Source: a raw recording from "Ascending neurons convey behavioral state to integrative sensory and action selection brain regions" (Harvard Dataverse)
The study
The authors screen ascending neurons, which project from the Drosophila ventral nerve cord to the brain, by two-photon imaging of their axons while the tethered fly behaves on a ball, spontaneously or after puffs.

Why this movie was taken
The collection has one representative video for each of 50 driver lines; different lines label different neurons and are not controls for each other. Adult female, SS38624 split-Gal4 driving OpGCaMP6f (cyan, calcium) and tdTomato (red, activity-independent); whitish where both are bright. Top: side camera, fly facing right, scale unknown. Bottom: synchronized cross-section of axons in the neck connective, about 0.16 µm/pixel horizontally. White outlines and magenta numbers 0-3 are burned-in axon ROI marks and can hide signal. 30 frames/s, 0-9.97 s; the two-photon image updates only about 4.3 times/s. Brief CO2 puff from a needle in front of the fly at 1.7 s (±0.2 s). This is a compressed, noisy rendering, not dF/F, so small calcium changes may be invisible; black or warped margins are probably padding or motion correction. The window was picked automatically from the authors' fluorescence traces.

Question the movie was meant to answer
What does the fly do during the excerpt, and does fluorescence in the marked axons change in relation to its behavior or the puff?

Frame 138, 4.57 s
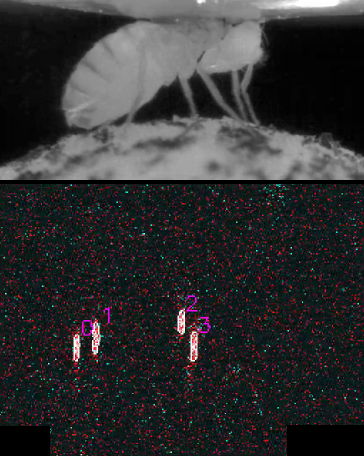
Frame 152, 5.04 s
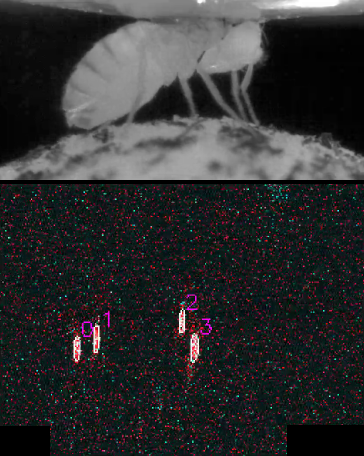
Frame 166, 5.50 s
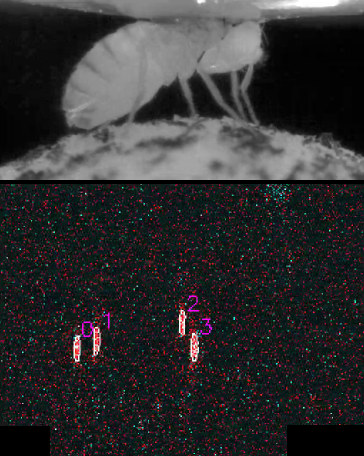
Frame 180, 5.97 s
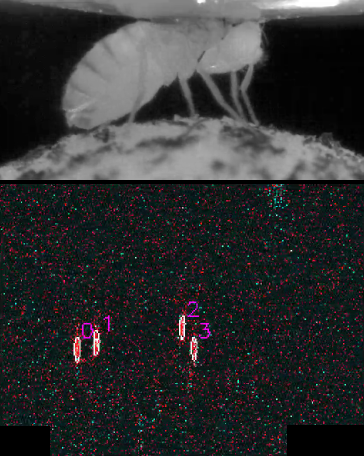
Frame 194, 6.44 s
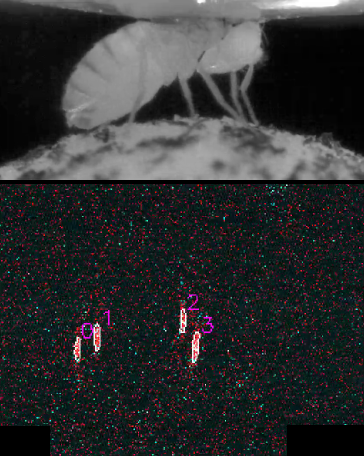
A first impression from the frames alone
Calcium declines unevenly over seconds while the posture is nearly constant. Frames: the legs stay planted from about 3.2 s to the end, yet the axons go from strongly raised at 3.97-4.57 s to near the walking level at 8.07 s, with partial recoveries before and after. A fixed posture or leg-load code would predict a steadier signal. Inference: the neurons may carry a fading trace of the recent halt, retreat or puff, or an internal arousal state, or their sensory drive may adapt. GCaMP decay alone is unlikely to account for a signal lasting several seconds and recovering.

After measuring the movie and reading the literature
Standing-fly neck signal fades while legs creep
In one stand of one fly, calcium in four nerve fibres running to its brain rose sharply when walking stopped, then dropped by about 40% over one to two seconds and wavered, but the legs and ball crept during the main drop and the mouthparts bulged out later, so the cause cannot be told.

What cannot be settled comes first. This is one stand in one fly, and the drop cannot be separated from the fly's settling: ball position and an exponential in time describe it equally well and are 98% correlated. Against strongly autocorrelated noise the trend reaches only p 0.075, though p 0.006 with milder autocorrelation. Further stands, raw dF/F and joint angles or muscle activity are needed and unavailable.

What is seen: when the fly plants its legs at about 3.2 s after a short retreat, calcium in the marked ascending axons climbs to more than four times the walking level within 0.7 s (28 to 121). The rise goes with the halt, not the puff at 1.7 s. It then drops by about 40% in 4 of 4 axons, with a time constant near 1 s, to a plateau around 70. The halo green/red ratio also falls (p 0.005), but significantly in only 2 of 4 axons, and the red halo itself declines slightly over the stand. Red is level during the main drop.

The first reader's description needs two corrections. The signal nears the walking level in one image only, at 8.07 s. And posture is not fixed: from 3.7 to about 6.5 s the ball creeps about 3 pixels toward the head, the middle leg drifts about 2 pixels and the abdomen sinks; at 8.2-8.6 s a bulge, probably mouthparts, appears under the head. So 'constant posture' cannot be used to reject a posture or load code for the main drop.

Creep speed alone is a poor model. Indicator decay may shape the first second but cannot leave a plateau 2.5 times above walking. Later waverings are shared by axon interiors, even after regressing out area, position and red halo (p 0.009), but the halo does not show them (p 0.31). Tissue movement remains possible there.

None of the four other movies is a replicate. One, SS41822, has a long post-walk stand: raised, not declining, with similar scatter. The window was picked from fluorescence traces, which favours a peak and so a later fall; clipping and compression could distort its size.

The nearest paper is the source itself, PMC10076225, which describes rest-encoding ascending neurons and suggests postural muscle tone or release from movement-driven inhibition. BRK ascending neurons (PMC11446846) are active only in some halts. What is left as new is a within-stand time course in one stand of one line. Best reading: a rest or halt signal with an overshoot during settling (about 50%); memory or arousal is neither excluded nor supported.

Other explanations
1. Fading trace of the halt, retreat or puff, or internal arousal (first reader). For: decline outlasts the puff by seconds. Against: not separable from settling; rise follows the halt, not the puff; recoveries are not predicted by a simple fading trace. About 15%.
2. Tissue movement, focal-plane change or display non-linearity. For: ROI 3 area varies twofold; over the stand G correlates with ROI vertical position (r -0.54) and area (r 0.45); red halo declines too (rho -0.39); interior red is near saturation; halo does not confirm the waverings. Against: joint regression leaves the exponential at t = 5.2 and the others below 1; red halo is level during the main drop; green/red halo ratio still falls (p 0.005, significant in 2 of 4 axons); interior waverings survive regression on area, position and red halo (p 0.009). About 15% for the main fall, about 35% for the waverings.
3. OpGCaMP6f decay after a burst. For: tau 1.05 s equals the roughly 1 s decay quoted in the paper. Against: decay to walking level predicts about 33 at 7.4 s and 28 at 9.7 s (tau 1 s; 50 and 35 for tau 2 s); observed window means are 77-89. Excluded as the whole account, likely a component. About 8%.
4. Ball-pushing activity. For: ball creeps toward the head; BRK ascending neurons are active in ball-pushing. Against: timing mismatch with creep speed; no link of this line to BRK. About 7%.
5. Chance slow fluctuation in a single stand (AR(1) p 0.075 or 0.006). About 5%.
6. Bleaching: excluded as main cause by the partial recoveries and the far lower level during earlier walking.

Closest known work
Nearest, opened: PMC10076225, the same dataset; rest ANs raised during rest, plus the muscle-tone idea. Left as new: only the within-stand time course (overshoot, then lower wavering level) in 1 stand of line SS38624.
PMC11446846 (opened, passages): BRK ascending neurons, six axons, active only in a subset of halts, with ball-pushing or grooming, and raising leg resistance. Similar: ascending, halt-linked, not constant across halts. Differs: other line, four axons here, no decline over a still stand described in the passages read.
PMC7752136 (opened, passages): leg proprioceptive interneurons; 13B-alpha tonic with a small transient and hysteresis of about 20%; some 9A-alpha cells adapt to vibration. Similar: overshoot-then-hold form has a sensory precedent. Differs: local VNC cells, imposed movement.
PMC6197219 (opened, passages): ascending-axon imaging in the connective, dorsal MAN events during behaviour; no within-stand decline seen in the passages read.
PMC13009157 and PMC7347388 (seen in search only, not opened): hair-plate limit detectors; slow postural leg motor neurons. Leads only.

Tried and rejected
Constant posture: rejected at the few-pixel level. Indicator decay alone: rejected by the raised plateau. Puff-locked response: onset is about 1.5 s late, at the halt. Creep speed as sole driver: poor fit. Mouthpart movement as cause of waverings: no correlation after 5.9 s (r -0.15, p 0.57). Spliced frames: a jump every 250 frames (11 to 12, 260 to 261) looks like a codec keyframe; the duplicated two-photon image was dropped. Halo confirmation of the waverings: failed twice. Trend against strongly autocorrelated noise: p 0.075. Frame 68 was lost to ROI detection. A check failed on an import. Could processing make it? The images are clipped, outlined, shrunk and compressed, ROIs are redrawn each image, and the window was picked automatically from fluorescence traces, which favours large peaks and hence a fall after one; rest is one excerpt. Clipping could distort sizes and the apparent time constant.

